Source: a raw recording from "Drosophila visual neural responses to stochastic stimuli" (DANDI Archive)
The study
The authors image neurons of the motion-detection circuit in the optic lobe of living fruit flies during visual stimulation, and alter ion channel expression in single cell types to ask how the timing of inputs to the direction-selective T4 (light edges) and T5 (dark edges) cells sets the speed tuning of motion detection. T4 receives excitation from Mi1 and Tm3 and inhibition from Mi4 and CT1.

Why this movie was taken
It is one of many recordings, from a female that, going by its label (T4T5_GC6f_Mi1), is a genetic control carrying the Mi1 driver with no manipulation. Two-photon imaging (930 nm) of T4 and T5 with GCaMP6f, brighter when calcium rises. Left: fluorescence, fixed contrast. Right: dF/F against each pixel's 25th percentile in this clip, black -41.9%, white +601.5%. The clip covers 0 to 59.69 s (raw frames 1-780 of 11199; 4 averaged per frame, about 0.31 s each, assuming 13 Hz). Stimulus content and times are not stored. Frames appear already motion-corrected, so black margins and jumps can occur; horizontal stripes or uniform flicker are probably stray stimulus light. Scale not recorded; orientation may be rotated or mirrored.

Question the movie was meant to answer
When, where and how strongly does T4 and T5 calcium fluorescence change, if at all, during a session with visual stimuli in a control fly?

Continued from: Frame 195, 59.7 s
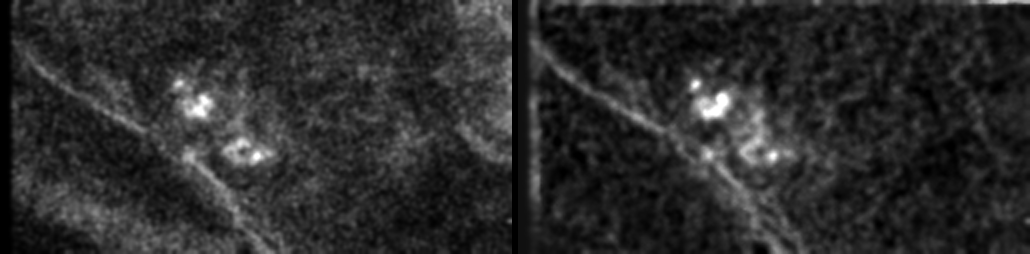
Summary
T4 and T5 cells compare excitatory and inhibitory inputs from neighbouring points in visual space, so calcium should rise locally when edges move in the direction a cell prefers. In this control fly most of the labelled population stayed near resting calcium, interrupted by five bursts. Each was a sweep in which compact terminal arbors lit and faded in turn, about 0.3 s apart. The first two (10.8-12.6 and 22.8-24.6 s) ran toward the border of the imaged field. The third and fourth (33.5-35.4 and 45.5-47.7 s) ran the opposite way on a parallel track. The fifth (from 58.8 s) replayed the first, arbor by arbor, until the clip ended. The oblique band, probably dendritic, was strongly active only in the first burst, after the arbors began, and in the third, before them. After each completed burst, fluorescence fell to near rest within about a second or two, fitting calcium clearance and GCaMP6f decay, with refocusing perhaps hastening some drops. A stimulus crossing retinotopic neighbours probably explains the sweeps.

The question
The movie answers this well for when and where, and less well for how strongly. T4 and T5 calcium fluorescence clearly changes in five bursts about 11-13 s apart, with near-baseline calcium between them apart from weaker local events, such as a lone arbor at 18.5 s and the band at 36.3-37.8 and 42.2 s. The strongest rises are in small arbors, which reach the top of the dF/F scale, about +600% or more (11.4, 34.2, 59.7 s). The band rises strongly in raw fluorescence, and in dF/F averages about +200% at 12.6 s and +150% at 33.8 s, while tract axons rise moderately. Two other flies with the same control genotype, which I also examined, burst at similar session times, so the bursts are almost certainly driven by the stimulus. Saturation, a baseline taken from the clip itself and focus shifts limit the amplitudes. Nothing in the recording labels T4 apart from T5, and no stimulus record is stored.

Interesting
The third and fourth sweeps reversed the first two and lay about one arbor's width to the side. Neighbouring lobula plate layers are tuned to opposite directions (PMC5582866), so opposite edges probably drove adjacent layers. I am confident of the order and the offset, moderately sure of the cause. Mapping each arbor's preferred direction would test it.

The bursts also alternated in kind. The first, third and fifth used the straight tract, and the first and third the band, while a uniform background rose. The second and fourth used curved axons without a strong band response, while the background fell. The background adds equally to dim and bright tissue, so it is probably stray screen light. Light edges driving T4, then dark edges driving T5, would explain this and make the band T4 dendrites in the medulla. I am moderately confident. Stimulus records, or a driver labelling only T4, would settle it.

The fifth burst lit the same arbors in the same order 48 s after the first, and single arbors changed more than sixfold while surrounding neuropil barely changed. I am confident of the repeatability and sparseness in these few frames, less of their limits. Longer recordings would show how reliable each arbor's response is from repeat to repeat.

